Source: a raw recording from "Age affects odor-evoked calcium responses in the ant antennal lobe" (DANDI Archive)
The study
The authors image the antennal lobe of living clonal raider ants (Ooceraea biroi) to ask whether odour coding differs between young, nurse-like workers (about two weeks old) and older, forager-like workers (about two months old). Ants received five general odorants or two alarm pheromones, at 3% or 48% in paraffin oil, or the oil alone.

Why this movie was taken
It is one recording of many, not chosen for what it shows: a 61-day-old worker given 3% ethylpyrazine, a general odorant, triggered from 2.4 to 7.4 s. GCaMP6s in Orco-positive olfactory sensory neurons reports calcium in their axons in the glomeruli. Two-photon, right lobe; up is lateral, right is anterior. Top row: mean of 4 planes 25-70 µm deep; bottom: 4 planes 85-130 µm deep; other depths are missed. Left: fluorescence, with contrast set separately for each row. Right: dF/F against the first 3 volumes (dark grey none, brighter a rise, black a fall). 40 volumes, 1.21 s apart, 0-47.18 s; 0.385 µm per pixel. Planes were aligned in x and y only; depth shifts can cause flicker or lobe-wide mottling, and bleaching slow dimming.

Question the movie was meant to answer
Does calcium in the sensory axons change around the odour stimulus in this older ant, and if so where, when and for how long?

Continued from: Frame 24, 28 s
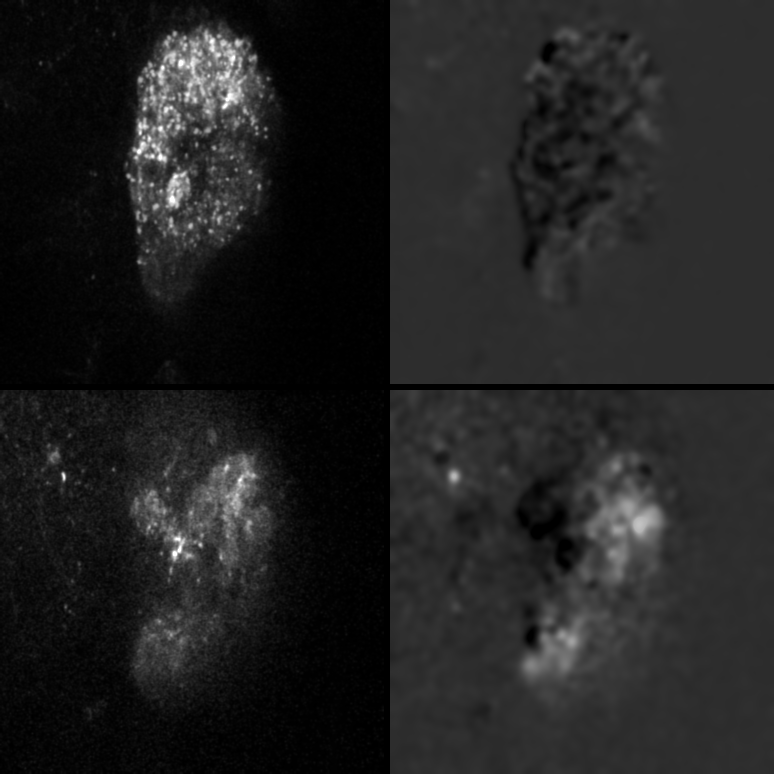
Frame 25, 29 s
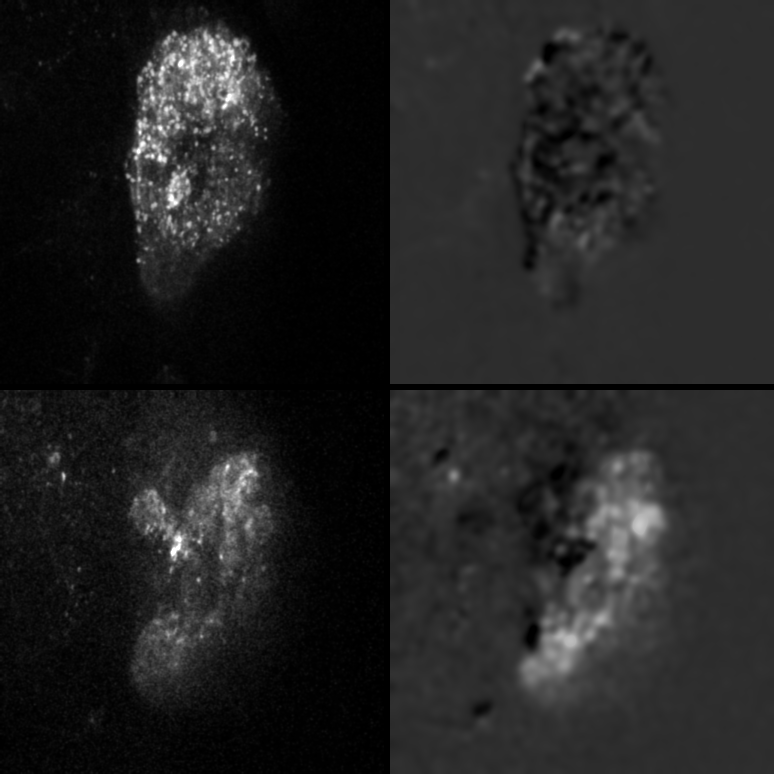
The brain moves back in depth by 29 s, and the deep axons regain much of the pattern seen before the last jump. The posterior-lateral cluster sharpens and its near-uniform fall breaks into scattered patches within one volume, which supports displacement over inhibition, although a fall remains at the central knot. At the same time, the band joining the anterior-lateral and medial clusters returns. Faint strands and puncta now run between these clusters in the fluorescence, so the band probably marks axons that have re-entered the sampled planes. Neurons newly recruited about 22 s after the trigger ended would be less likely to switch on just as the anatomy shifts.

The glomerulus at the anterior edge stays in place and slightly regains strength, to about 77% above baseline, more than twice the rise around it. Its calcium therefore shows no clear recovery yet. The shallow lobe keeps its fine mesh of falls, with no glomerulus lit.

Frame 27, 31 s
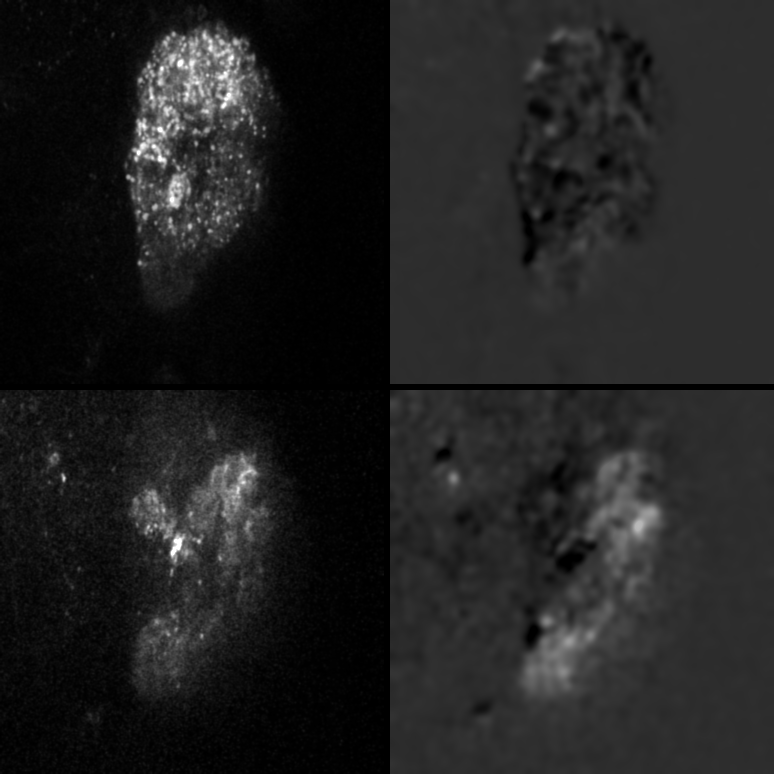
The deep axons hold the same pattern through 30 s, then lose part of their raised signal within one volume, most likely because the brain moves in depth again. By 31 s the rises across the anterior-lateral and medial clusters dim together and the band between them thins. At the central knot, a scattered fall condenses into one sharp streak, while the medial cluster's beaded anterior margin becomes smoother. Calcium clearance could dim terminals, but would not by itself rearrange these axons.

The glomerulus at the anterior edge narrows and dims along with this wider rise, from about 73% to 60% above baseline, some 24 s after the trigger ended. Its surroundings lose nearly as much, so displacement probably explains most of this drop. The patch remains the strongest point, and only continued decline with stable anatomy would show that its calcium is clearing.

In the shallow lobe, a diffuse medial rise at 30 s has mostly faded by 31 s, too brief to separate from movement.

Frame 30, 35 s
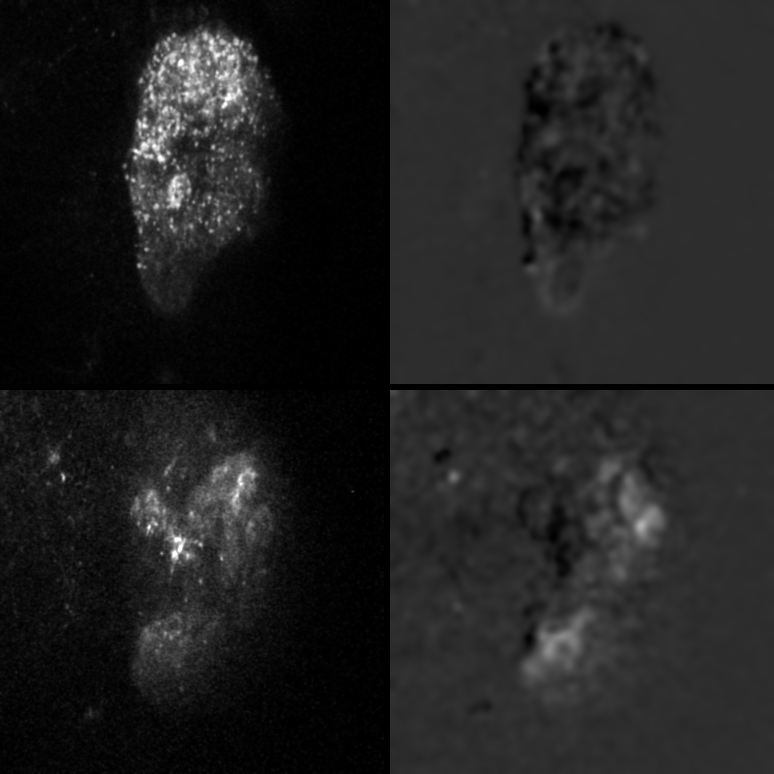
The brain probably rocks between two positions, carrying different axons in and out of the sampled planes. The band joining the anterior-lateral and medial clusters almost disappears at 33 s, returns at 34 s and goes again at 35 s, each time within one volume. The falls at the central knot and posterior-lateral cluster change with it. At 35 s the medial cluster and the anterior edge show rounder outlines, and a thin rim of raised signal rings the medial tip of the shallow lobe, as expected if that tip shifted. Such reversals show that the band is not following slow calcium clearance. They could reflect rhythmic gut or muscle movement, undersampled at 1.21 s per volume.

The glomerulus at the anterior edge stays compact and raised in both states, between 50 and 58% above baseline about 28 s after the trigger ended. That is clearly below the 73% of 30 s, and its lead over the surrounding tissue has also narrowed, so its calcium may now be falling slowly. So long a response to a 5 s pulse is not exceptional for this ant: with propionic acid, another deep site stayed lit to the end of the recording.

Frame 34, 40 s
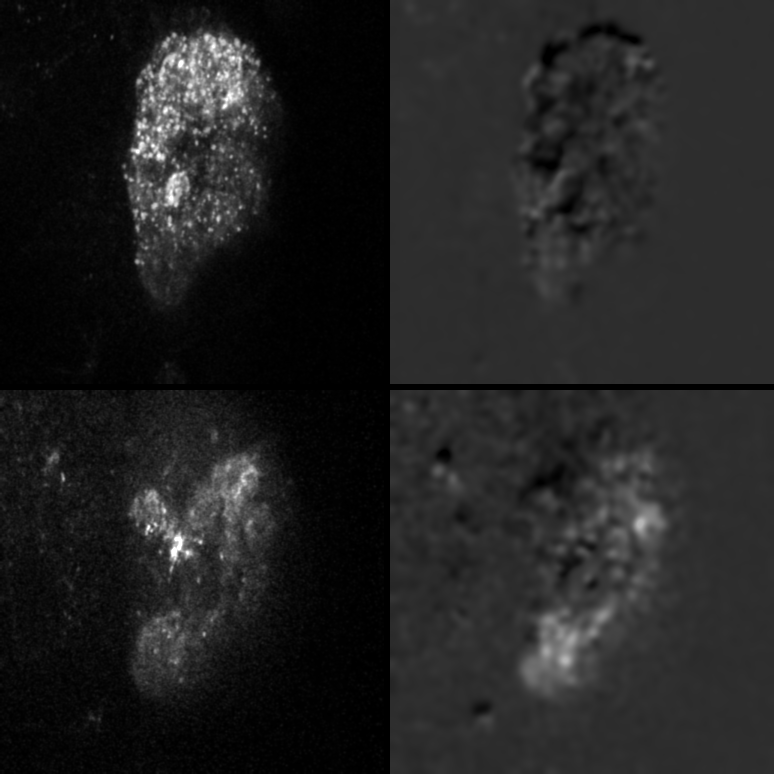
The glomerulus at the anterior edge of the deep lobe slowly loses calcium, then appears to brighten as the brain jumps at 40 s. From 35 to 39 s the deep axons change little in arrangement and lie near their baseline position, yet the patch fades from about 50% to 38% above baseline, well below the 63% it showed at 18 s with the tissue similarly placed. Decline with stable anatomy fits partial clearance, about 31 s after the trigger ended. The rise beside it shrinks to a narrow streak, and the medial cluster's rise weakens after 36 s.

At 40 s the medial cluster refills and a grainy band again joins it to the anterior-lateral cluster, within one volume and without further odour, while the patch returns to about 55%. Sharp puncta enter the medial cluster and band, so different axons have probably been sampled, and part of the patch's recovery is probably displacement.

In the shallow lobe, the medial half falls at 36 s and then recovers by 40 s, when a dark rim lines the lateral edge. The lobe keeps its outline, so the direction of movement in depth cannot be told. No shallow glomerulus lights.

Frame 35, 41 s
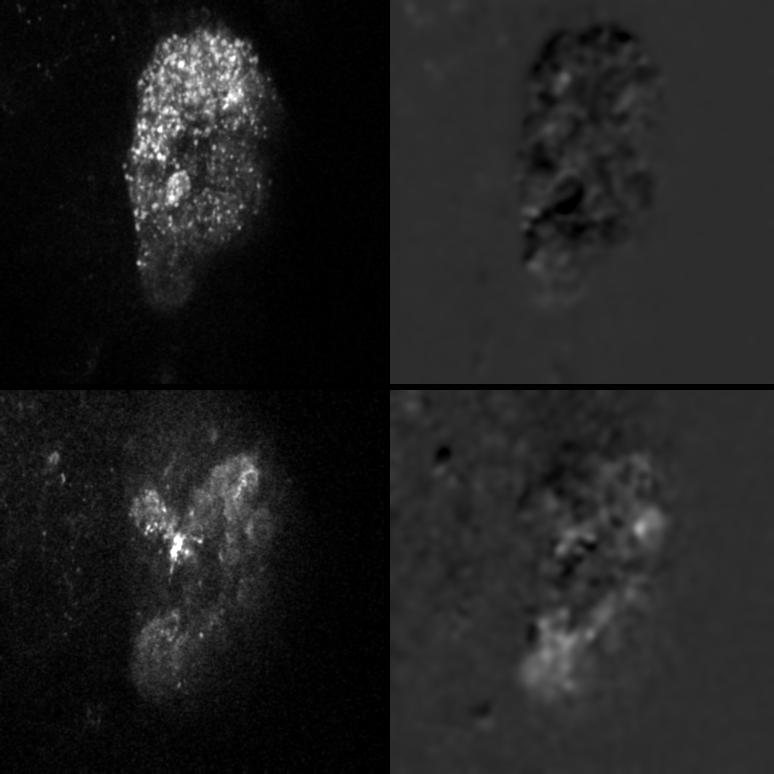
The brain moves partway back from the previous jump, and the sensory axons show no new response. The sharp puncta that had entered the deep medial cluster and its band largely disappear within one volume, leaving a smoother, slightly weaker rise. This reversal supports reading the 40 s refill as displacement. The return is incomplete: in the shallow lobe falls persist along the lateral edge and a fall beside the compact posterior patch now reaches the posterior edge, while a new rise borders the central knot.

Grainy rises around the anterior-edge glomerulus fade, and the patch itself dims from about 55% to 45% above baseline, almost 34 s after the trigger ended. The fluorescence still shows a small rounded outline there. Its lead over the tissue around it drops only a little, so most of this one-volume dimming probably comes from the tissue moving. The patch nevertheless stays below its level at 18-30 s, as expected if calcium is clearing slowly from a glomerulus that is still active or still loaded.

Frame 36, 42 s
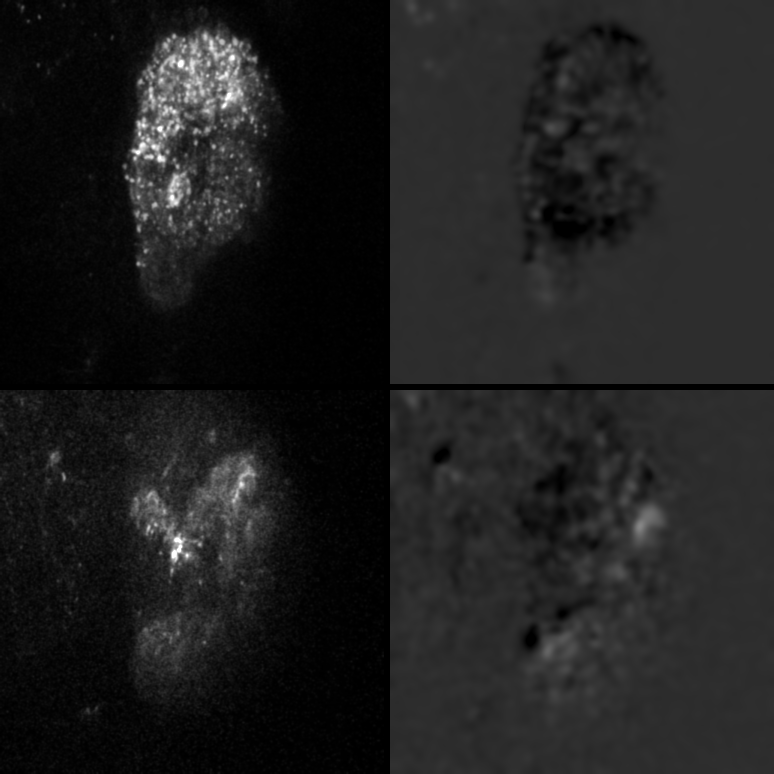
The brain shifts again, and the wider deep rise collapses within one volume while the anterior-edge glomerulus dims but stays raised. The band joining the anterior-lateral and medial clusters disappears, along with the rise beside the central knot. The medial cluster keeps only a small grainy rise, now bordered by sharp falls along its lateral and posterior-lateral edge, much as at 13 s. In the fluorescence its outline looks smoother and its anterior strands are lost, so different axons have probably been sampled; calcium clearance alone would not do this. In the shallow lobe, the fall beside the compact posterior patch moves to the tissue medial to it, also without a clear glomerular pattern.

The anterior patch stays in place at about 35% above baseline, some 35 s after the trigger ended, with only about 5% in the tissue around it. At 13 s, with the deep axons similarly close to baseline, it stood at 55%. Its separation from the collapsing rise again marks it as one glomerulus, and its lower level at a comparable position supports slow, incomplete clearance of calcium.

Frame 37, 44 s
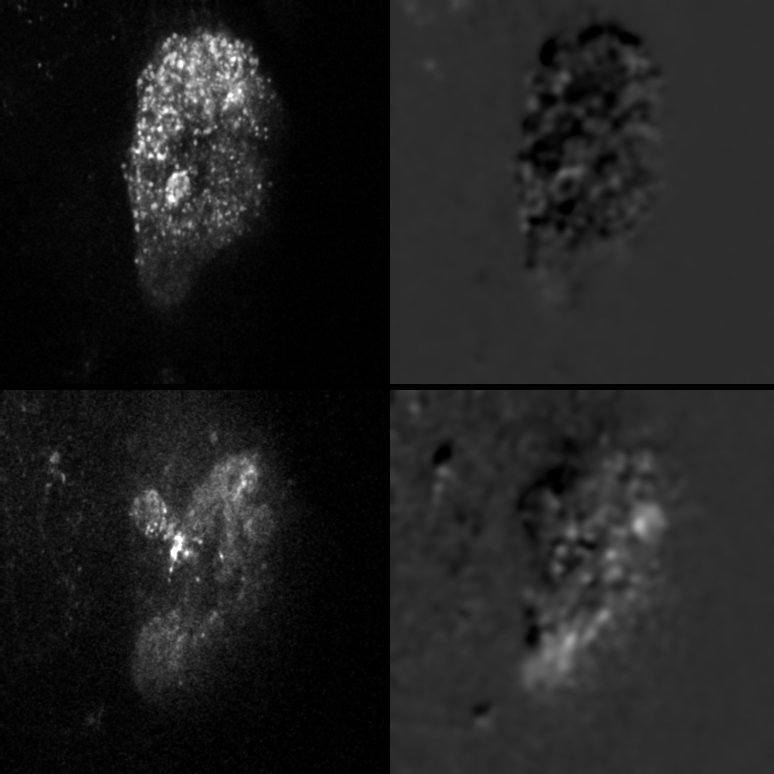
The brain swings back, and the deep axons lost from view at 42 s return within one volume without further odour. Beaded strands reappear along the anterior side of the medial cluster and toward the anterior-lateral cluster, and raised streaks and spots follow the same course. This supports reading the 42 s collapse of the wider rise as displacement rather than calcium clearance. The posterior-lateral cluster now looks rounder, with a sharper fall along its lateral edge, and the small spot posterior to the medial cluster loses signal again, both fitting a new depth. In the shallow lobe, the fall medial to the compact posterior patch breaks up, while a coarse mesh of falls spreads laterally and posteriorly, following no glomerulus.

The anterior-edge glomerulus brightens from about 35% to 55% above baseline, some 36 s after the trigger ended. Its signal becomes rounder, matching a faint rounded outline in the fluorescence, so it probably covers one glomerular unit. A rise this abrupt, arriving with the returning anatomy, is probably a change in how much of the glomerulus is sampled rather than renewed firing.

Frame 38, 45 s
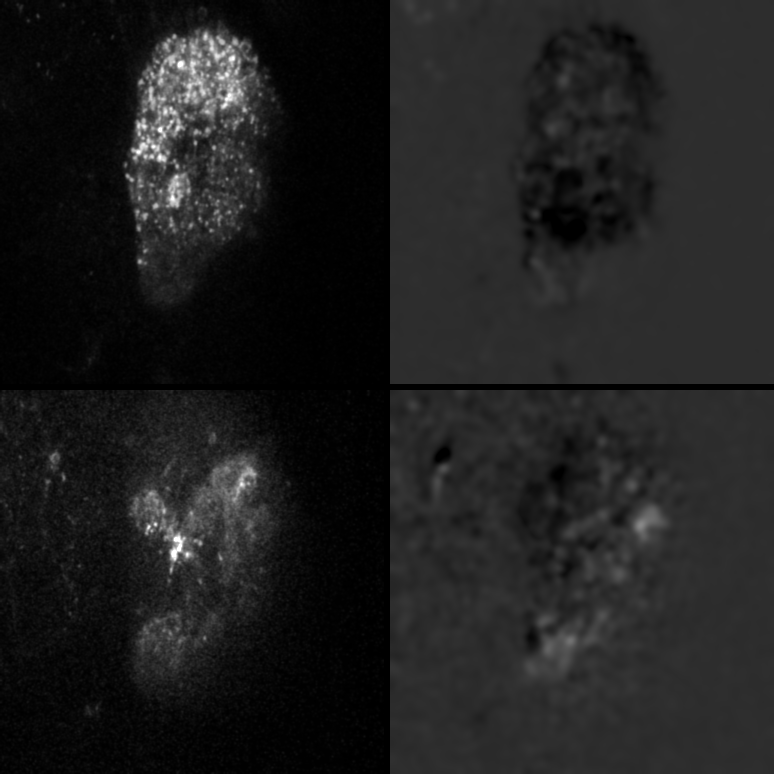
The brain shifts again, returning close to its 42 s state, and the sensory axons show no new response. In the shallow lobe, the coarse lateral mesh of falls smooths out while a strong fall re-forms just medial to the compact posterior patch, where it lay at 42 s. Its recurrence within two volumes suggests that the tissue revisits a similar position, rather than that one glomerulus is being inhibited.

Deeper, the medial cluster's rise shrinks and its anterior streaks fade as the beaded strands lose definition. Falls at the posterior-lateral cluster also soften, and the spot posterior to the medial cluster regains signal. Rises and falls weakening together fit displacement better than calcium clearance.

The anterior-edge glomerulus drops back to about 33% above baseline, almost exactly its level at 42 s, about 37 s after the trigger ended. Its brightness thus tracks the two positions from one volume to the next, while its calcium stays raised in both.

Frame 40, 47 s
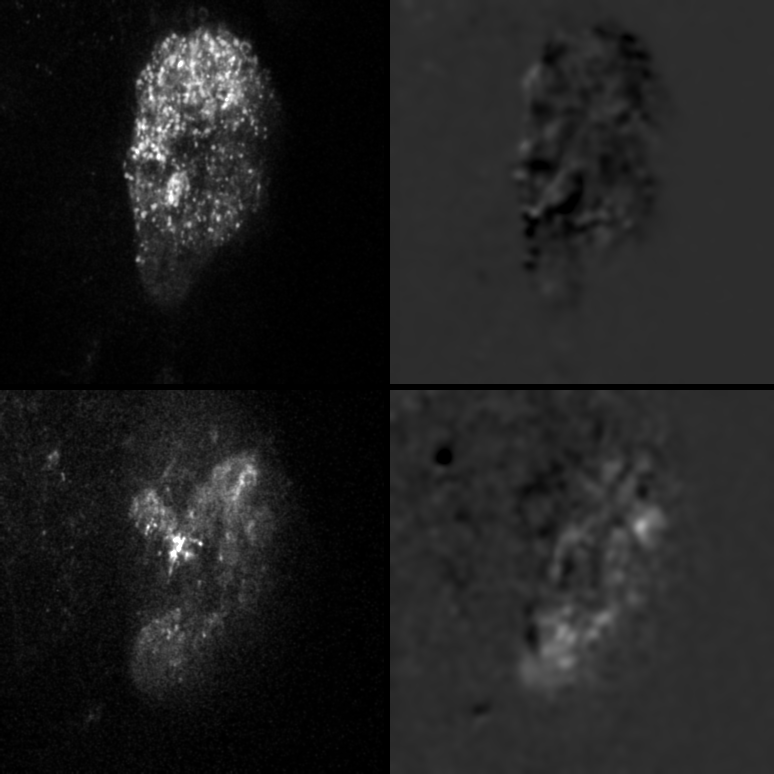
The brain shifts twice more, and the recording ends with the anterior-edge glomerulus still raised and no clear new odour response. At 46 s the posterior-lateral cluster falls in a broad crescent while the medial cluster's rise becomes grainier. By 47 s that fall breaks up, and raised signal again links the medial and anterior-lateral clusters. A curved rise now borders the central knot, whose branches extend farther anteriorly, as expected if different axons entered the planes. In the shallow lobe, the fall medial to the compact posterior patch narrows to a sharp streak with a rise along its edge, a pairing that fits displacement better than inhibition.

The anterior-edge glomerulus climbs back to nearly 50% above baseline almost 40 s after the trigger ended, so the dip at 45 s came from movement. Over the whole trial it peaked near 80% at 24-29 s, partly inflated by displacement, and has since recovered only in part. This ant therefore shows one likely responding glomerulus. The same site lit with a similar delay and persistence in a second ethylpyrazine trial but not with propionic acid, which a lasting depth offset would not predict. An oil-alone trial would still be needed to tie it to the odorant itself.

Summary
Olfactory neurons in the antenna send axons to glomeruli, where incoming spikes admit calcium that GCaMP6s reports. In insects generally, neurons sharing a receptor converge on one glomerulus, so a response should fill a compact unit. Here the axons rest through 2 s, with only faint flicker, and show no clear response by 6 s, late in the 2.4-7.4 s odour trigger. A compact patch about 10 µm across at the anterior edge of the deep lobe then brightens from 7-8 s, reaches nearly 60% above baseline by 12 s and about 64% by 21 s, peaks near 80% at 24-29 s, and is still 33-55% up over the last 10 s. The medial and anterior-lateral clusters gain wider rises, notably from about 21 s, which come and go within single volumes as the anatomy changes. Nearly the whole lobe falls at 23 s; the deep axons return by 24 s and the shallow ones by 25 s. These wider swings most likely reflect the brain moving, which carries different axons through the sampled planes, rather than widespread excitation or inhibition.

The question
Calcium very probably rises in one glomerulus, at the anterior edge of the deep lobe, and no broad, prompt response to 3% ethylpyrazine appears in the sampled depths. The rise starts around the end of the odour trigger, 5-6 s after it began, and lasts to the end of the recording with only partial recovery: in volumes with the deep axons near their baseline position, it falls from about 60% at 18-19 s to 33-40% at 38-45 s. It survives the near-return to baseline position at 15 s, when its surroundings are only 7% up. The same site brightened with a similar delay and persistence in a second ethylpyrazine trial of this ant, amid different movement, but not with propionic acid. That makes a depth offset an unlikely cause, although displacement does change its brightness from volume to volume and inflates the peak. Wider medial rises, seen at 25 and 40 s, are probably mainly movement. A weak response elsewhere could be hidden, oil alone was not compared, and these trials cannot establish an age effect.

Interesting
1. The responding glomerulus stays raised for almost 40 s after the trigger ended. This is longer than GCaMP6s decay alone would allow and could mean sustained firing, lingering odour or slow clearance; which one is a guess. With propionic acid another site in this ant also stayed lit to the end. Measuring odour at the antenna while recording receptor neuron spikes would separate these.

2. The response begins late. Propionic acid lit its deep site in this ant within 4 s of the trigger, whereas ethylpyrazine took 5-6 s here and slightly longer in the repeat. Slow build-up of this odorant at the antenna is possible, but untested; varying concentration and pulse length would show it.

3. The brain first shifts clearly around 4-6 s, then repeatedly changes position, and other recordings of older ants drift and shift too. An odour-evoked movement, or ongoing gut or muscle contractions, could drive this. Movement is likely; a link to odour is a guess. Filming muscles and gut during faster imaging, with odour and oil alone, would separate these causes.

4. Fine strands and bright spots appear outside the lobe, posterior-laterally, for example at 25 s. Olfactory axons would not be expected there, so these could be autofluorescent tracheae, other tissue or off-target expression. Their presence is clear, their identity unknown. Imaging ants without GCaMP, plus GFP and Orco antibody staining, would identify them.

